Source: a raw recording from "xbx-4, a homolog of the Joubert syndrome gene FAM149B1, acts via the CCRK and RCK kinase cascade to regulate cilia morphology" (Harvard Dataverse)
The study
The authors study XBX-4, the C. elegans homolog of the Joubert syndrome protein FAM149B1, in sensory cilia. They film GFP-tagged XBX-4 in wild type and in mutants of dyf-18, which encodes the worm's CCRK kinase, and use kymographs to measure velocities of any moving particles.

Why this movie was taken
It is one of many recordings of AWA, amphid and phasmid cilia, made to look for XBX-4 movement and compare genotypes. All deposited recordings are included, even those filed as not moving or discarded, so movement cannot be assumed. This one shows a live wild-type head at the cilia of the AWA olfactory neuron. Grey is XBX-4::GFP, from a gpa-4-derived AWA promoter (promoter and tag order inferred from the file name). Dendrites and autofluorescence may also appear; nothing is labelled. One plane, one channel (488 nm), 231 frames 0.301 s apart, 0 to 69.2 s; 512 x 512 px, 0.133 µm per pixel. No stimulus is recorded; age, immobilisation and orientation are unknown. Smoothed, fixed contrast, gamma 0.63, no bleach correction; bright spots may clip. Probably motion-aligned: shifting black borders, jumps or rotations can be artefacts.

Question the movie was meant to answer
Where is XBX-4::GFP in wild-type AWA cilia, and does any of it move along them, in which direction and how fast?

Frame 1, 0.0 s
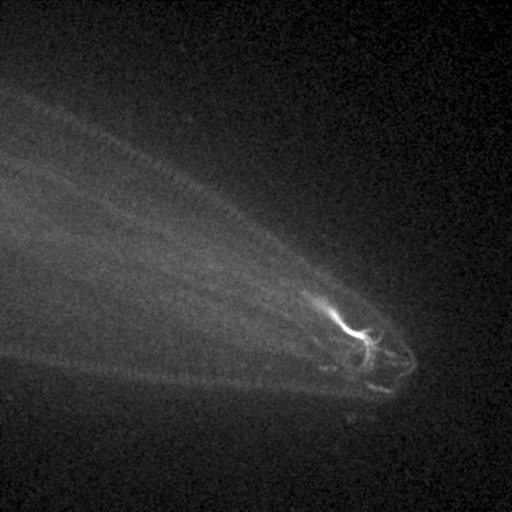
The system is the ciliated ending of AWA, an olfactory neuron that senses attractive odours such as diacetyl. Its dendrite runs forward to the nose, where the cilium, a microtubule-based antenna, divides into fine branches enclosed by sheath glia, enlarging the membrane available for odour receptors. In C. elegans cilia generally, kinesin-2 motors carry intraflagellar transport (IFT) trains toward the tips and dynein returns them, typically at about 0.5 to 1.3 µm/s. CCRK-family kinases such as DYF-18 help control cilium length and IFT, so the experiment asks whether XBX-4 travels like IFT cargo or stays put.

Here XBX-4::GFP is concentrated in one AWA ending just behind the nose tip, and little stands out in the dendrite behind it. It is strongest along a curved stretch roughly 10 µm long, probably the ciliary trunk, which fades into a blurred posterior end, either the ciliary base and distal dendrite or a part leaving focus. Anteriorly the ending splits into thin, dimmer processes, consistent with AWA's branches, which have less volume and perhaps less XBX-4. Faint streaks nearer the nose could be out-of-plane branches or cuticle autofluorescence. The brightest trunk may be clipped, hiding particles. One frame shows location, not movement.

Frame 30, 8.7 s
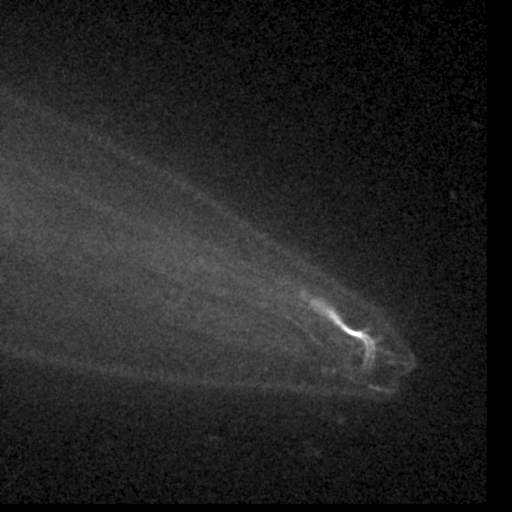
XBX-4::GFP keeps the same distribution in the AWA ending over these 9 s: the trunk stays strongest, the branches beyond the fork stay dimmer, and the dendrite behind shows no build-up. A stable pool like this could mean XBX-4 is held along the cilium, perhaps on its membrane or microtubules, but a balanced flow in both directions would look the same. No distinct particle can be followed along trunk or branches in either direction. Along the trunk, of which only about 3 µm near the fork is saturated, a particle 20% brighter than its surroundings and moving at typical IFT speeds should have stood out; fainter or tightly packed cargo could still pass unseen.

The animal, rather than the protein, probably accounts for the visible change. The head creeps forward about 3 µm, as specks outside slip backward relative to the nose. The trunk's posterior end broadens and blurs while the short side branches at the fork fade, which fits a slight tilt or focus shift better than branch retraction or XBX-4 leaving the cilium. Bleaching probably adds to this, because the surrounding head tissue also dims by about 12%.

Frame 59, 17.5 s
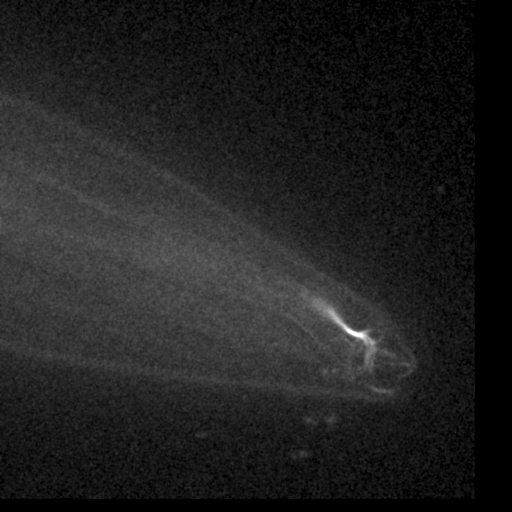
XBX-4::GFP remains a steady pool in the AWA cilium. The trunk keeps its strong signal, the paired processes beyond the fork stay dimmer, and no XBX-4 collects in the dendrite or at the branch ends. Any entry and exit are therefore roughly balanced, or much of the protein is held in place. No spot shifts consistently along trunk or branches, though a continuous stream of small, closely spaced particles would also look uniform at this sampling.

The short spur at the fork is clear again and faint, thin processes show intermittently behind the branches, while the trunk's posterior end softens. This supports the earlier reading that a small tilt or focus change, rather than branch remodelling, alters what is visible. The nose outline rounds too, as expected if the whole head rolls slightly. Specks outside slip back by another 1.5 µm or so relative to the nose, so the head probably continues creeping forward, with alignment keeping the cilium nearly fixed in view.

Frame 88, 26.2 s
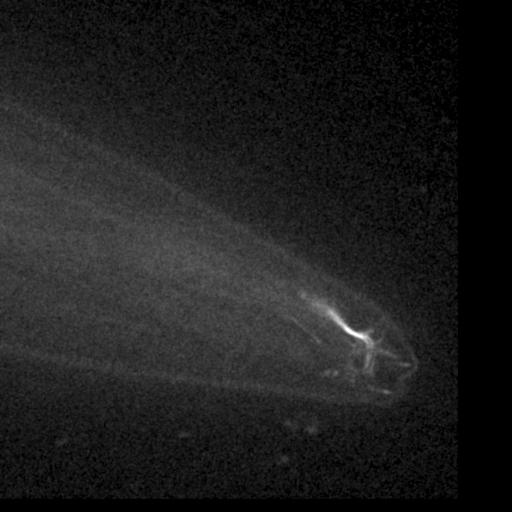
XBX-4::GFP stays as a steady pool in the AWA cilium: the trunk remains brightest, the paired processes beyond the fork keep their length, and no signal builds up in the dendrite or at the branch tips. AWA is therefore not visibly redistributing XBX-4. A thin process running from the fork toward the nose tip is now easier to follow and looks beaded. Its bead nearest the nose tip, bright at 24.7 s, stays within about 0.3 µm of one place from 18 to 26 s, while the other beads flicker without advancing. IFT cargo would have travelled several micrometres in that time, so the bead is more likely a fixed patch of the process or cuticle autofluorescence.

The finer processes behind the fork come and go, and an indentation sharpens beside the nose tip, as a continued slight roll of the head or focus drift would produce. Outside specks slip back about 2.5 µm relative to the head, roughly matching the alignment shift, which strengthens the case for forward creep. At about 0.3 µm/s, that creep could distort transport speeds if imperfectly corrected.

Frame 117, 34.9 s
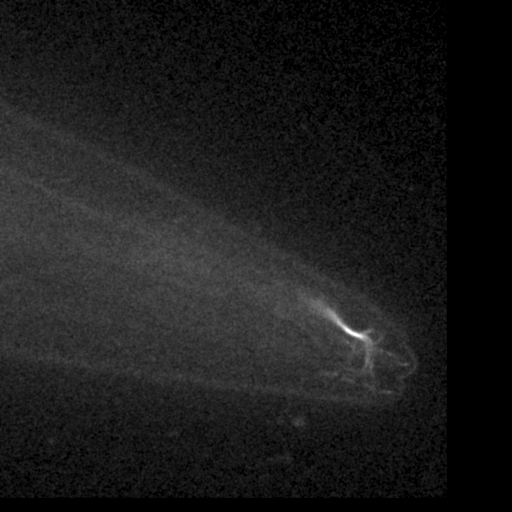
XBX-4::GFP stays concentrated in the AWA trunk, with dimmer branches and no new build-up in the dendrite or at the branch ends. AWA therefore appears to maintain this ciliary pool over 35 s, whether by retention or balanced exchange. Signal across the posterior trunk has fallen by about 36% since the start, and the surrounding head tissue has fallen by the same fraction, so bleaching probably explains most of the loss rather than XBX-4 leaving. No XBX-4 spot advances along the trunk or branches, and the bead near the nose tip still holds its place, as a fixed structure would.

The branch pattern is unchanged: the paired processes remain side by side, roughly 0.7 µm apart, and the hooked spur at the fork keeps its form. The trunk's posterior end widens slightly and softens, and a thin line behind the fork fades faster than the tissue around it, while the nose outline rounds. These changes favour slight rolling or focus drift over branch growth or retraction. Outside specks slip back only about 1.5 µm, so forward creep has probably slowed to roughly 0.2 µm/s.

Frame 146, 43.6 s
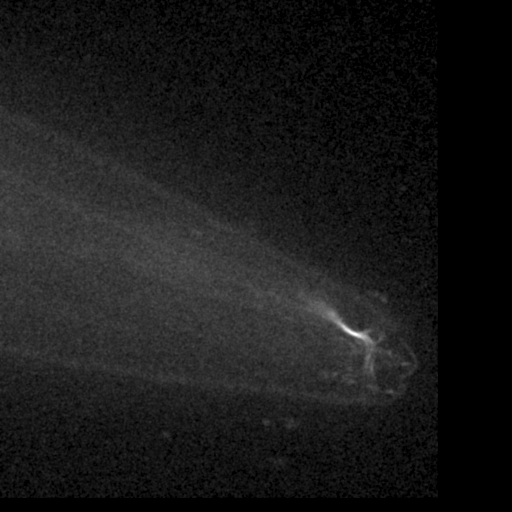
XBX-4::GFP still forms a steady pool in the AWA cilium, strongest in the trunk and dimmer beyond the fork, with no new build-up in the dendrite or at the branch ends. The process running toward the nose looks fainter, but the short bright stretch near its tip keeps its place to within about 0.3 µm, as it has since at least 18 s. The streak along the opposite lip, present since the start, now breaks into two fixed beads. At typical IFT speeds a particle would have moved several micrometres, so these are more likely fixed patches, in-focus branch segments or cuticle autofluorescence than cargo under way. Faint particles could still be missed.

The trunk's posterior end broadens to about 2 µm and blurs. From about 40 s a thin process begins to show about 2 µm to the midline side of that blurred tail. It appears along its length rather than from an advancing tip, so it is probably coming into focus as the trunk's tail leaves it, and a small tilt or focus change remains likelier than XBX-4 redistribution. Outside specks slip back only about 1 µm, so forward creep has probably slowed further, to roughly 0.1 µm/s.

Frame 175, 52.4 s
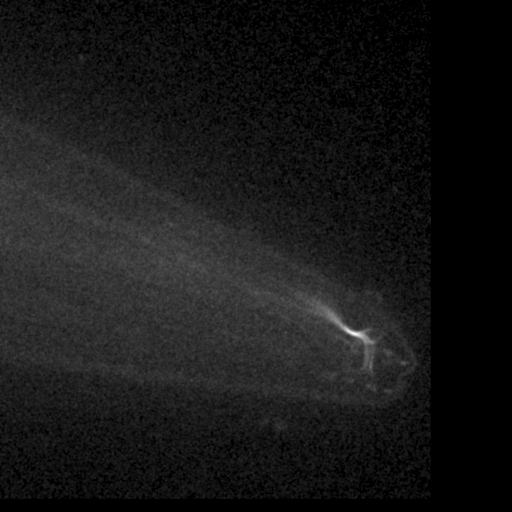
XBX-4::GFP keeps its steady pool in the AWA cilium. The trunk remains brightest and the processes beyond the fork keep about the same length and spacing, with no build-up at their ends. The short bright stretch near the nose tip has now held its place for more than 30 s, and the beads along the opposite lip stay on the same streak, strengthening the case for fixed structures or cuticle autofluorescence rather than IFT cargo. No spot can be followed along the trunk or branches, though faint or closely packed cargo could still be missed.

The trunk's posterior end stays broad and blurred, at about 2 µm, while the thin process beside it brightens although the surrounding tissue dims. This process lies about 2 µm to the midline side of the trunk's tail and runs forward to meet the trunk nearer the fork, so it does not simply continue the tail as the dendrite would be expected to. A backward-lying AWA branch or a neighbouring process coming into focus is likelier than XBX-4 newly entering the dendrite, and it stays far dimmer than the trunk. The hooked spur and paired processes keep their arrangement, which argues against remodelling. Outside specks slip back about 1 µm, so the head still creeps forward, at roughly 0.1 µm/s.

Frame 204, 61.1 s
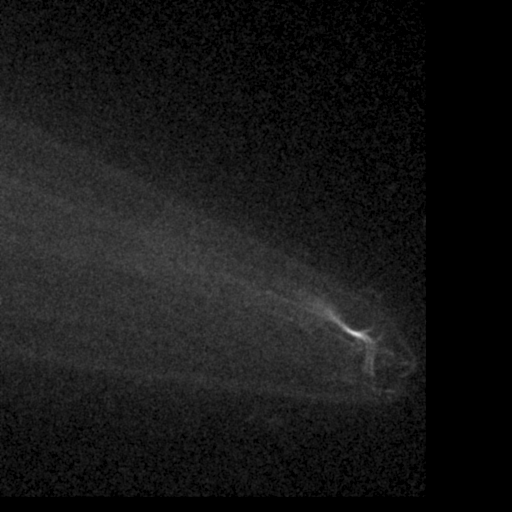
AWA still holds XBX-4::GFP in its ciliary pool: the trunk stays brightest, the branches beyond the fork keep their reach, and no spot can be followed along either. The thin process beside the trunk's tail holds its brightness while the tissue dims and can be followed for about 10 µm to where it meets the trunk. It has no advancing front, so it is more likely a backward-lying branch or neighbouring process in focus than XBX-4 arriving. A second, fainter process lies on its midline side.

A faint curved line again links the lip patch toward the branch ends. The same curved streak was visible earlier in the recording, so it is probably one fixed structure, either a fine AWA branch or the cuticle of the lip, passing in and out of focus rather than a new connection or IFT cargo. The trunk loses about 15 to 20% of its signal while the head tissue loses about 7%, and the nose-tip patch weakens without moving. The speck outside the worm also blurs, so focal drift probably adds to bleaching, alongside any head roll. Forward creep is only about 0.1 µm/s.

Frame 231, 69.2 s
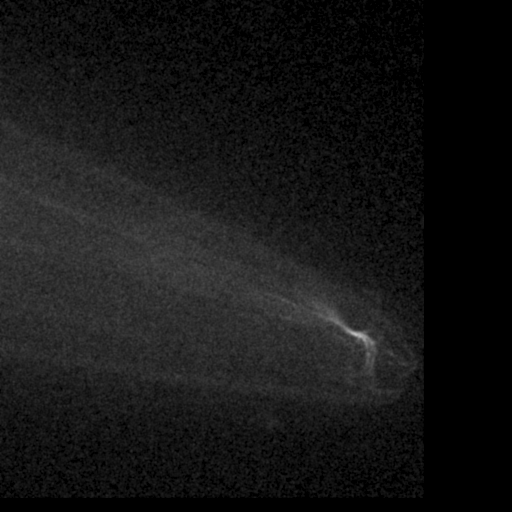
XBX-4::GFP ends the recording where it began, in the AWA cilium: strongest in the trunk, dimmer in the processes beyond the fork, with no build-up at their ends. No spot can be followed in either direction at any time, so the recording supports retention or balanced exchange and gives no transport speed. Faint or closely packed cargo, or fast cargo in the short branches, could still be missed.

Two fine processes now stand out beside and behind the trunk, diverging backward and lying a little over 2 µm apart, clearest near 68 s. The upper one meets the trunk about 5 µm behind the fork, and the lower one points forward toward the fork, as backward-lying AWA branches would, although neighbouring processes remain possible. The upper one brightens in place without an advancing front, while the spur at the fork fades by about a quarter and the trunk by about 20%, against only 8% in the surrounding tissue. A focus change or head roll explains opposite changes in neighbouring parts better than XBX-4 leaving the trunk, with bleaching adding a little. The blurred outside speck slips back by 0.5 µm or less, so forward creep has nearly stopped.

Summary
AWA senses attractive odours through a cilium near the nose, whose branches enlarge the membrane available for receptors. In C. elegans cilia generally, kinesin-2 and dynein move IFT trains along microtubules, and CCRK-family kinases help control IFT and cilium length. From 0 to 69.2 s, AWA kept XBX-4::GFP concentrated in one ending, strongest along a roughly 10 µm trunk and dimmer in the branches, with no build-up at branch ends. Stable retention or balanced exchange could maintain this pool.

The branches kept their arrangement: the paired processes stayed about 0.7 µm apart and the spur held its place, so no remodelling was seen. The trunk's posterior end blurred while a fine process beside it came into focus from about 40 s, which fits head roll or focus drift. Posterior trunk and head tissue dimmed together, by about 36% at 35 s, which favours bleaching. After about 44 s the trunk dimmed somewhat more than the tissue, probably from defocus rather than loss of XBX-4. The head crept forward about 12 µm in total, and had nearly stopped by the end.

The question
This movie answers the question partly. It shows location clearly: XBX-4::GFP is enriched in the AWA ciliary region, mainly the presumed trunk and more weakly the branches, throughout. Two other wild-type recordings of the set show the same bright trunk, whereas one dyf-18 recording shows XBX-4 in bright clumps. The ciliary base is not marked, so the boundary with the dendrite is uncertain.

It shows no detectable movement. Across all 231 frames no particle could be followed in either direction along trunk, branches or fine processes, so there is no speed to give. In the trunk, even one particle 20% brighter than its surroundings and moving at 0.3 to 1.3 µm/s should have been seen. In the 4 µm branches the test is weaker and would miss such a particle above about 0.7 µm/s. Saturation affects only about 3 µm of the trunk, and none after 52 s. The bead near the nose tip stayed in place from at least 18 s to the end, and the lip streak was present from the start. Faint or tightly packed cargo, slow drift and diffusion remain possible, so XBX-4 cannot be called immobile.

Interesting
1. XBX-4 appears stronger in the trunk than in the branches throughout. It may be retained there, or the thinner branches may simply hold less protein. I am confident of the brightness difference but not of enrichment. Co-expressing a membrane or cytosolic marker in AWA and comparing ratios in unclipped z-stacks would test it.

2. Fine processes run backward beside the trunk. One shows from about 40 s, about 2 µm to the side of the trunk's tail, and another fine line behind the fork is visible from the start. They converge forward on the trunk and fork, and another wild-type recording shows fine processes pointing backward from the fork, so backward-lying AWA branches are likelier than distal dendrite. I am confident they are real and moderately sure of this identity. A transition-zone marker, an AWA membrane marker and z-stacks would test it.

3. The ciliary pool persists without visible particles. XBX-4 might be anchored, or exchange by diffusion or by IFT too faint to see. My confidence in any one mechanism is low. FRAP of the trunk or a branch would measure exchange, and two-colour imaging with an IFT protein would show whether trains run in the same cilium.

